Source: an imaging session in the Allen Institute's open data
# The VIP response to a missing flash depends on which picture came before

When a familiar picture flashes in a steady rhythm and one flash is left out, VIP interneurons in mouse visual cortex become active. This response is usually described as a general surprise signal that carries nothing about the picture. In the mouse described here it did carry something, at least in the later part of the session. A gap in the repeats of one of eight familiar pictures raised the VIP cells of two visual areas strongly, while a gap in another barely moved them. A third picture held the same cells at a high level for as long as it kept flashing.

The cells had modest picture preferences of their own, but mostly they rose and fell together, and the picture set how far. One reading is that they form a shared control, turned up by running and arousal and held down by visual input, with each picture holding it down in its own way.

## The circuit and the experiment

VIP cells are inhibitory neurons named for the vasoactive intestinal peptide they make. Other work has shown that they mainly inhibit somatostatin interneurons, which inhibit both the dendrites of pyramidal cells and the VIP cells themselves. Active VIP cells can therefore release pyramidal cells from inhibition. They follow running and pupil size, and in primary visual cortex they respond to faint gratings but are suppressed by strong ones, the reverse of somatostatin cells (Millman and colleagues, eLife, 2020).

This Allen Institute session followed their calcium signals, about nine times a second, in one adult female mouse. Twelve cells lay 154 µm deep in primary visual cortex (V1). Fourteen lay in the neighbouring lateromedial area (LM), seven at 150 µm and seven at 225 µm. Five more apparent LM cells were faint copies of cells in the plane above and are left out.

After five minutes of grey screen, a natural picture flashed for 0.25 s every 0.75 s for an hour, with grey in between, and the mouse earned water by licking when the picture changed. On 162 occasions a flash was omitted. The mouse had seen these pictures in 37 earlier sessions, but omissions in only two. She caught 62% of changes in the first 40 minutes and then largely gave up, catching 8% in the last 20. Five more minutes of grey screen and ten passes of a 30-second film followed.

Activity is given in SD, each cell's own standard deviation during the task, measured from its resting level. Pictures go by their catalogue numbers. The pictures themselves were not available, so nothing here can say what they look like. In the figures, grey bars mark flashes, a dashed box marks the omitted one, and error bands and bars are standard errors.

## 1. The picture sets the size of the omission response

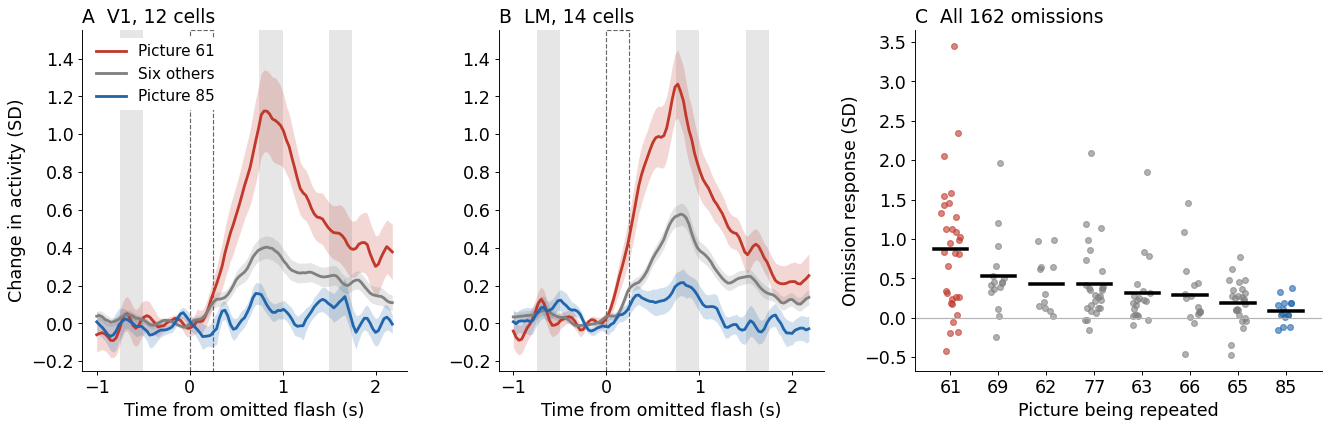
Omissions excited 24 of the 26 cells. Late in the gap, before any picture had returned, the population stood on average 0.43 SD above its level just before the omission. That much is the standard result for familiar pictures (Garrett and colleagues, eLife, 2020).

The average hides a wide range. The response was 0.87 SD when picture 61 was omitted and 0.09 SD when picture 85 was omitted, with the other six in between. Picking extremes exaggerates a difference, but the best and worst pictures chosen on half of the data still gave 0.77 and 0.13 SD on the other half, a sixfold range. The picture accounted for 20% of the variation between omissions, against 6% with picture labels shuffled (p = 0.001). V1 and LM ordered the pictures broadly alike (r = 0.61 when measured on separate omissions), and 25 of the 26 cells responded more after picture 61 than after picture 85.

Behaviour did not explain this. The picture still accounted for 18% after allowing for running, pupil size, gaze, licking, brain movement and time in the session. When the mouse stood still, the two pictures gave 1.19 and 0.04 SD. The tissue surrounding the cells changed by less than a tenth as much as the cell bodies.

The effect has limits. It leans on picture 61, and the other seven did not differ reliably among themselves (p = 0.11). It was clear in LM but marginal in V1 alone. It also emerged late. In the first 20 minutes, when responses were small, the six omissions of picture 61 gave 0.16 SD, the same as the other pictures. Afterwards it gave 1.03 SD against their 0.39.

The only detectable difference was in amount. The mean response of all cells identified the omitted picture 23% of the time, where chance is 12.5%. With that mean removed, the pattern across cells scored 13%.

Work on the larger dataset concluded that VIP omission activity lacks information about which stimulus was omitted (Najafi, Russo and Lecoq, iScience, 2025). This session likewise finds no subset of cells that stands for a particular missing picture, but it shows that the shared signal need not be equal for all pictures. No prediction is required to explain that, because the missing picture is also the one just seen. My guess is that each picture leaves a different aftermath in the local circuit, with inhibition that fades quickly or rebounds after picture 61 and lingers after picture 85.

## 2. Another picture holds the cells high, and running amplifies it

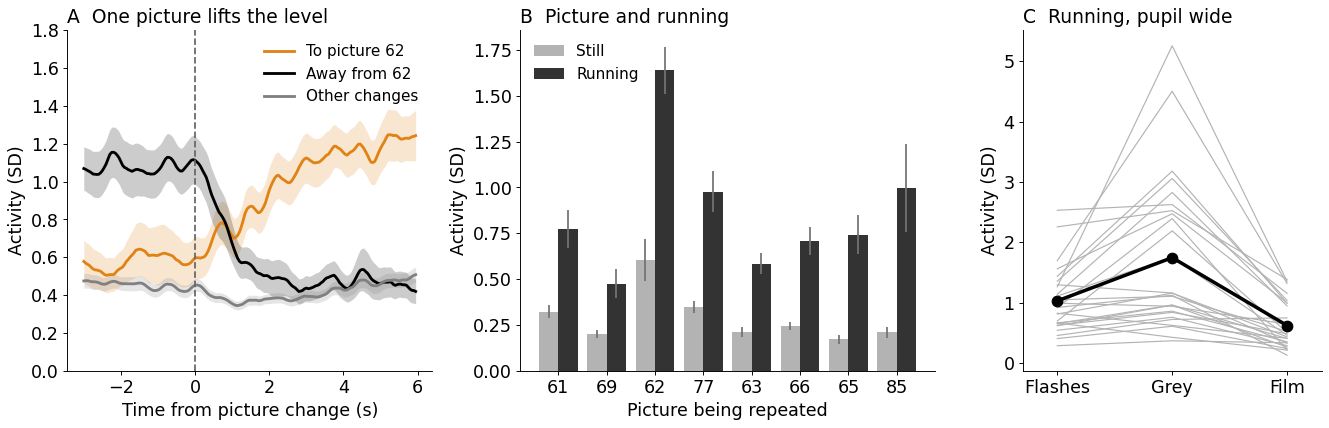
During ordinary repeats of picture 62 the population sat at 0.99 SD, against 0.36 SD for the other seven pictures. It was the most effective picture for 21 of the 26 cells, and it led in both areas. The level built slowly. After a change to picture 62, activity climbed from 0.58 SD to 1.13 SD by the fifth flash, about three seconds later. After a change away from it, activity fell from 1.09 to 0.51 SD by the third flash (panel A).

Picture and movement reinforced each other (panel B). Under the other pictures, running lifted the cells from 0.24 to 0.75 SD. Under picture 62 it lifted them from 0.61 to 1.64 SD, twice as large a step, at similar speeds and pupil sizes (p = 0.008 for the interaction). In proportion the two rises were alike, as though running multiplied whatever level the picture allowed.

This sustained level did not predict the omission response across the eight pictures (r = 0.26, not significant). Picture 62 gave only an average omission response, perhaps because the cells were already high. Picture 61 gave only a modest sustained level, yet during an omission the cells climbed as high as they did after picture 62. A single scale of picture strength therefore cannot easily explain both.

A plausible mechanism is the mutual inhibition between VIP and somatostatin cells. If picture 62 has little contrast in the part of the visual field these cells serve, it would recruit few somatostatin cells. The VIP cells could then gain ground flash by flash, and faster when running adds drive. The contrast is a guess, and the slow decay of the calcium signal must contribute to the gradual climb.

## 3. A blank screen releases the cells

The same reasoning predicts that no picture at all should be at least as effective, and it was. With the mouse running at 11 to 13 cm/s on average and her pupil equally wide, the population stood at 1.03 SD during the last 12 minutes of flashes, 1.75 SD on the grey screen and 0.62 SD during the film (panel C above). Grey beat the flashes in 22 of 26 cells and the film in 25. It was not reliably above picture 62, which left the cells about as active as a blank screen did.

The rise and fall within a quarter of an hour are hard to attribute to steady drift of the microscope. The grey screen before the task had the same effect: with the mouse still, 23 of 26 cells were more active there than during the first 12 minutes of flashes.

The film was the period of most running in the session, so movement alone could not keep these cells active against a rich visual scene. One observation does not fit simple suppression. During the first pass of the film the cells were as active as on grey, at 1.87 SD, and only in the nine later passes did they settle to between 0.28 and 0.76 SD. Strong arousal may have overridden the suppression. The cells were already high before the film began, the pupil was wider than in any later pass, and the largest burst came 21 seconds in, as the mouse resumed running after a pause.

An omission can then be seen as a short sample of grey screen. Much of the response may be the start of a return to the level these cells adopt when nothing holds them down.

## 4. LM rises slightly before V1, and the next picture ends the rise

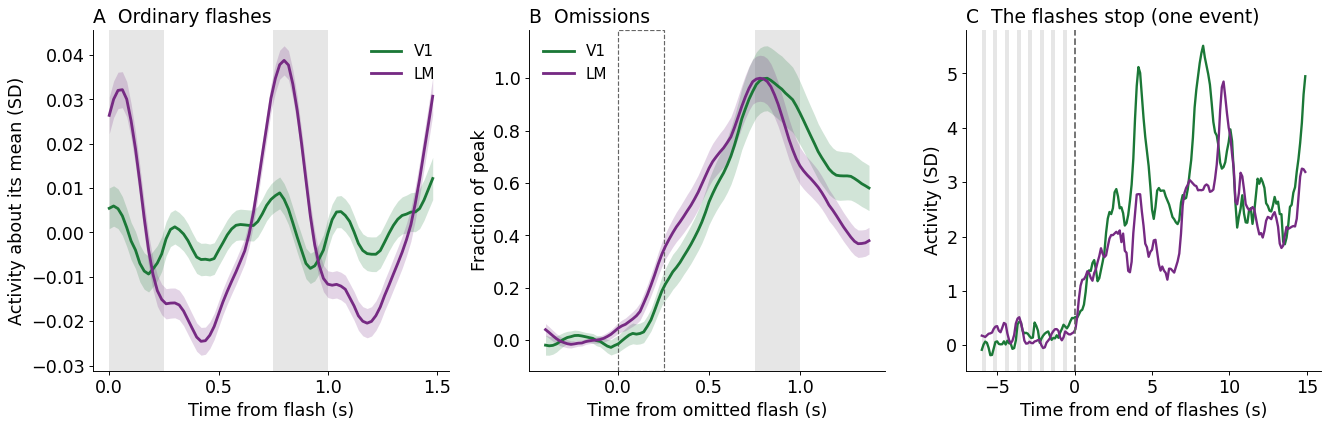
Between ordinary flashes, LM cells dipped and then climbed to a small peak at about the moment the next picture arrived (panel A). This ramp was reliable in 9 of 14 LM cells and 4 of 12 V1 cells. It measured 0.048 SD in LM and 0.010 SD in V1, although the gap narrowed to twofold when the mouse was still.

LM also led during omissions (panel B). It reached half of its peak 0.39 s after the flash was due, and V1 did so at 0.49 s. The lead of 0.10 s, about one imaging frame, had a 95% interval of 0.03 to 0.19 s. It came mainly from picture 61, after which LM led by 0.18 s. After the other seven the lead was 0.04 s and not distinguishable from zero. Both areas peaked together, at 0.79 and 0.81 s, just after the picture returned, which argues against a clock offset between them. Firing inferred from the calcium signal rose about eightfold through the gap and lost most of that gain within a quarter of a second of the picture's return.

The cells gave no sharp signal at the moment the flash was due. They climbed until a picture stopped them. When the flashes ended for good, they kept climbing, from 0.3 SD to 2.3 SD within three seconds (panel C). That was a single event, and the mouse had just begun to run. The omission response also showed no sign of recent history. Once picture and behaviour were allowed for, it depended neither on how many times the picture had repeated (p = 0.78) nor on the time since the last omission (p = 0.95).

These results fit release from inhibition better than a brief error signal, though a fixed rhythm cannot separate release from a mounting expectation of the next picture. The lead of LM could mean that it passes the signal back to V1, or simply that its VIP cells escape inhibition sooner after some pictures. Earlier surveys found little difference between areas, so it may be particular to these small patches of cortex.

## 5. Single omissions recruit few cells or many

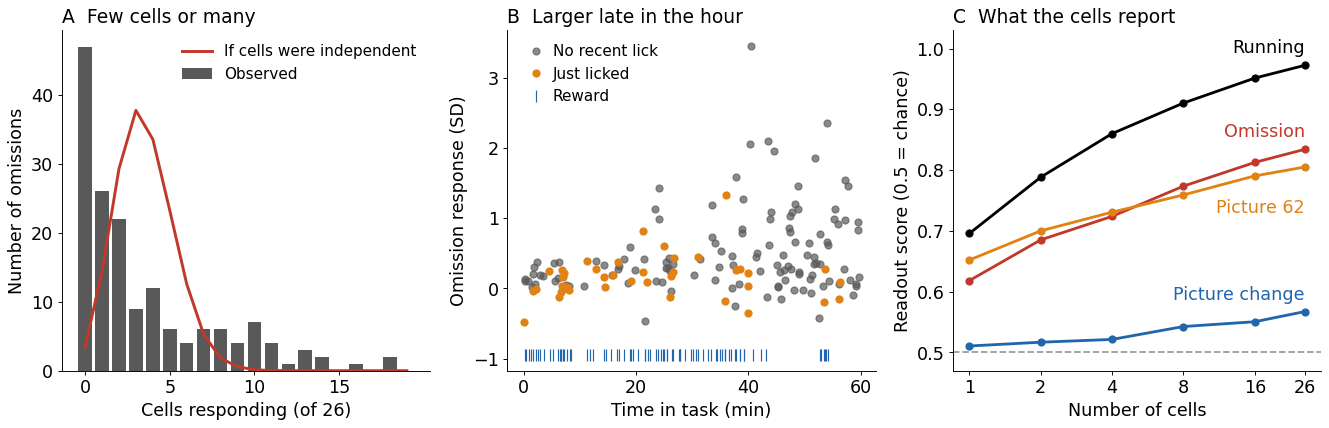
The smooth average ramp is built from irregular events. The median cell produced 2.6 detectable calcium events a minute, with a range of 0.2 to 10. They came in clusters: 26% of intervals were shorter than two seconds, against 9% expected for random timing. Omissions took up 3.4% of the task but held 17% of the summed event size.

The average cell responded clearly to only 14% of omissions, where a clear response is one larger than on 97.5% of ordinary flashes. Cells tended to respond or fail together (panel A), partly because picture and time in the session affected them all. On 45% of omissions at most one cell responded, where independent cells would give 11%. On 20 omissions ten or more cells responded, which independent cells would almost never do. The largest fifth of the omissions supplied 62% of the total response. Small responses are lost in noise here, so a failure need not mean silence.

The sharing crossed the border between areas and continued outside omissions. All 325 pairs of cells were positively correlated from second to second, on average 0.43 within V1, 0.34 within LM and 0.32 between them. The two area averages correlated at 0.75. Pupil, running, licking and the stimuli together predicted 45% of the population's variation in held-out periods, yet with these removed the areas still correlated at 0.60. A common input, perhaps cholinergic or from higher cortex, probably brings many VIP cells near threshold at once. Unmeasured movements such as whisking could also contribute.

A downstream reader would learn most about the animal's state (panel C). On a scale where 0.5 is chance and 1 is perfect, a typical single cell distinguished running from stillness at 0.70 in held-out trials, eight cells at 0.91 and all 26 at 0.97. For omissions the scores were 0.62, 0.77 and 0.83. All 26 cells recognised picture 62 at 0.81. For a change of picture, the event that earned water, they reached only 0.57.

The cells were not interchangeable, however. During ordinary flashes they named the current picture out of eight 34% of the time. Their mean alone scored about 20%, and the pattern with the mean removed scored 32%. Picture 77, for example, lifted LM cells 0.35 SD above the least effective pictures but V1 cells only 0.10 SD.

## 6. The omission response is small while the mouse is licking

Omissions within 1.5 s after a lick produced 0.16 SD, against 0.51 SD for the rest (panel B above). This difference survived allowing for picture, running, pupil and time (p = 0.01). The response also grew through the hour, from 0.16 SD in the first 20 minutes to 0.41 and then 0.61 SD, while activity during ordinary flashes barely changed (0.41, 0.41 and 0.48 SD). The cells signalled omissions best after the mouse had mostly stopped working.

The size of that growth is uncertain, because the focus appears to have drifted, changing some cells' resting brightness threefold. Cells that brightened over the hour went from 0.10 to 0.76 SD. Cells that dimmed went from 0.22 to 0.48 SD, a trend that was not significant on its own. Drift probably inflates the growth, but changes in behaviour and in the mix of pictures account for about half of it.

Reward did not excite the population either. Between 1.5 and 3.5 s after a detected change, activity fell by 0.13 SD, with 22 of 26 cells declining, even though the pupil widened by about 7%. Part of that came from leaving picture 62, and the fall was 0.09 SD for changes among the other pictures. Only one cell showed a reliable early rise. Here VIP activity and pupil size, which usually move together, parted. In mice first learning an auditory task, reward activates most VIP cells across the cortex (Szadai and colleagues, eLife, 2022). Long training may have removed that response in this mouse, or licking and drinking may belong to a state in which visual VIP cells receive little drive.

## 7. More VIP activity did not mean better detection

If VIP cells open the cortex to visual input, high activity might be expected to help the mouse. It did not. During the first 40 minutes the cells were more active before missed changes than before detected ones, 0.67 against 0.37 SD. The difference in activity no longer predicted the outcome once running, pupil, time and picture were allowed for (p = 0.51). The mouse missed more when she ran, and the cells reported the running.

Picture 62, which kept the cells highest, was also the change she detected least often: 3 of 13 times, against 13 of 14 for each of pictures 69 and 85. Across all eight pictures, higher VIP activity went with poorer detection (rank correlation −0.83). Most of that relation disappeared when only long periods without licking were compared (−0.35, not significant), although picture 62 remained far above the rest. A weak picture could both free the VIP cells and be hard to see, without one causing the other.

The mouse did notice omissions. She licked at 40% of the pictures that followed one, against 14% of ordinary repeats, as though the returning picture were new. But the size of the VIP response did not predict whether she would lick (67 omissions, p = 0.40).

## What this adds up to

In this one mouse, upper-layer VIP cells in V1 and LM rose and fell largely together, with smaller picture preferences of their own. Their activity rose with running and arousal, and visual input limited it, to a degree and with an aftermath that depended on the picture. They said little about the change the mouse was trained to find. Their likely effect is to loosen inhibition when an active animal receives little visual drive, though neither somatostatin nor pyramidal cells were recorded to confirm it. Recording somatostatin cells with the same pictures would test the idea directly: they should be weakly driven by picture 62, and should fall quiet sooner after picture 61 than after picture 85.

